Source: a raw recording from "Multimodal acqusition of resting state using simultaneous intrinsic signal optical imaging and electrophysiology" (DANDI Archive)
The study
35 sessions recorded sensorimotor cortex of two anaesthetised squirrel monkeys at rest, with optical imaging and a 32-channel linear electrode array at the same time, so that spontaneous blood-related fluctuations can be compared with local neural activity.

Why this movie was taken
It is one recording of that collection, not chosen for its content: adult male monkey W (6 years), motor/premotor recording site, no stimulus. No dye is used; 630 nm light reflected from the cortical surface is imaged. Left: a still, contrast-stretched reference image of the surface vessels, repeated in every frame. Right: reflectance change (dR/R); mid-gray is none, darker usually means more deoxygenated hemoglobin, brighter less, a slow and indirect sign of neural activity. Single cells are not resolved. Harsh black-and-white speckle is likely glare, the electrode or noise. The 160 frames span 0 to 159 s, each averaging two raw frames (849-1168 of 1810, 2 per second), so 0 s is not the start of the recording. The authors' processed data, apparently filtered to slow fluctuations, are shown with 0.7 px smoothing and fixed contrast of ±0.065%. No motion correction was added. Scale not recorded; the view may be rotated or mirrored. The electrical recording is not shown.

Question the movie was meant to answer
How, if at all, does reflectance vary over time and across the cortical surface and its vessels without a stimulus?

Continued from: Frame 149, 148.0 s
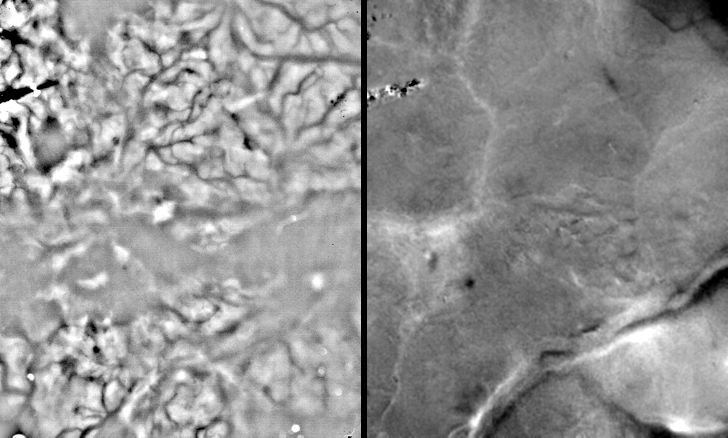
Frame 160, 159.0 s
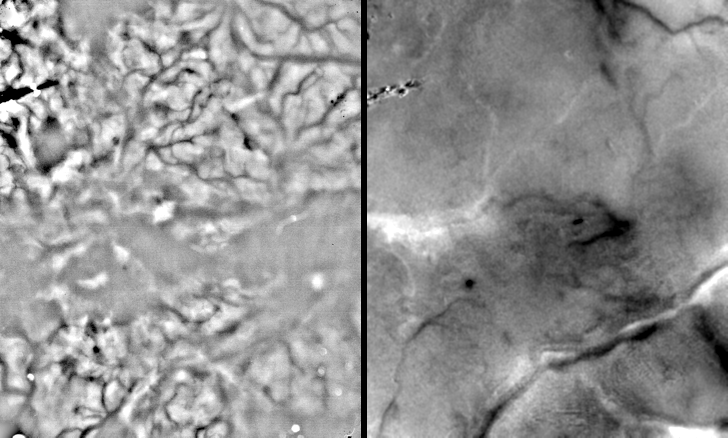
The mid-field territory enters another low-oxygen or blood-rich phase inside the far edge, and this time vessels lead tissue. The converging branches darken from 150 to 152 s, while the wider patch and a thin line along the upper border follow mainly at 157 to 159 s. That order fits dilation or oxygen-poor upstream blood better than delayed drainage of that tissue.

The branching vessel turns dark down to the large lower vessel by 154 to 155 s, but its lower segment clears by 159 s while the converging branches are darkest. This weakens the 129 s inference that they drain into it.

The bright halo at the junction peaks near 155 s, then shrinks toward the outer trunk, which is still brightening at 159 s, while the far part of the lower branch turns dark. The uppermost tissue recovers while its vessels stay sharply dark, again fitting delayed drainage. Across the large vessel, bright tissue darkens; ripples there suggest movement contributes to the vessel's reversing edges.

Over the movie, blood supply or volume therefore varies patch by patch relative to the field average, probably through local arteriolar tone, with no single rhythm visible. A swing common to all patches would be hidden here, and neural causes remain untested.

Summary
In resting cortex, arterioles set the oxygen supply, neurons and glia consume it, and surface veins carry away what remains. At 630 nm, tissue or vessels darken when deoxyhemoglobin or blood volume rises. Here that balance never settled, and neighbouring patches often moved in opposite directions relative to the field average. The branching vessel was dark at 0 s while much tissue was near baseline. Mid-field tissue and its trunk went through their broadest dark phase at 12 to 18 s. By 34 s the mid-field territory was bright and the uppermost vessels dark. Around 77 to 82 s mid-field tissue darkened again as the branching vessel brightened, and this opposition returned more strongly at 129 s. At 159 s the converging branches were dark while the trunk was still brightening. The mid-field region is not one unit: its trunk and its upper border varied almost independently (r = 0.05). In some swings tissue changed 1 to 3 s before a nearby vessel, fitting delayed venous drainage; at other times they changed together or vessels led. Local arteriolar tone probably drives the patches. In anaesthetised rats, vasomotion is driven by the arterial tree and is largely independent of spontaneous neural activity (PMC12715225), and human cortex shows oscillations confined to local regions with phase varying across each (PMC6099526). Vessel identity, blood flow and neural activity were not measured here.

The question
The movie answers partly. It clearly shows that reflectance varies without a stimulus, over seconds and in space: the mid-field territory is bright at 34 s, dark at 82 and 129 s, and mixed at 159 s. Vessels vary as well as tissue, and the branching vessel goes from dark (0 s) to bright (82 and 129 s). It cannot show whether the whole field also rises and falls together, because the field average is nearly constant (about 0.0003%, against 0.014% in small patches), as in the other recordings of this study that were compared. A shared signal has probably been removed, and that forces some apparent opposition: removing a global signal is suspected of creating spurious negative correlations (PMC4923135). The movie also cannot separate oxygenation from volume or show neural causes. Filtering to roughly 0.01 to 0.1 Hz shapes the timing, and slight movement affects large-vessel edges.

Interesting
1. The same mid-field patch, with its converging branches, darkens repeatedly (near 16, 77, 129 and 159 s) within similar borders. It may be a supply or drainage unit. Recurrence is clear, but the cause is uncertain. The lower converging branch and the branching vessel's bend vary strongly in opposition (r = -0.82), whereas the trunk does not (about -0.1), so not all of the opposition looks like a uniform by-product of processing. Angiography and flow imaging could map its arterioles and veins, and unprocessed data would test whether the opposition is real.

2. The order of tissue and vessel changes is not fixed. The branching vessel's outer limb is darkest 2 to 3 s after its tissue near 45 s and about 1 s after it near 122 s, whereas vessels lead at 150 to 159 s. Averaged over the whole movie, vessels and flanking tissue change nearly together. Drainage and upstream inflow or dilation may alternate; I am moderately confident. Multiwavelength imaging with vessel diameter and flow measurements could separate them.

3. Swings often recur 11 to 23 s apart, but this is not good evidence for a vasomotor rhythm: noise limited to the same frequency band peaks about every 14 s, and the spacing differs between patches. Full unfiltered recordings, compared with blood pressure, respiration and electrode activity, could test for real oscillators.

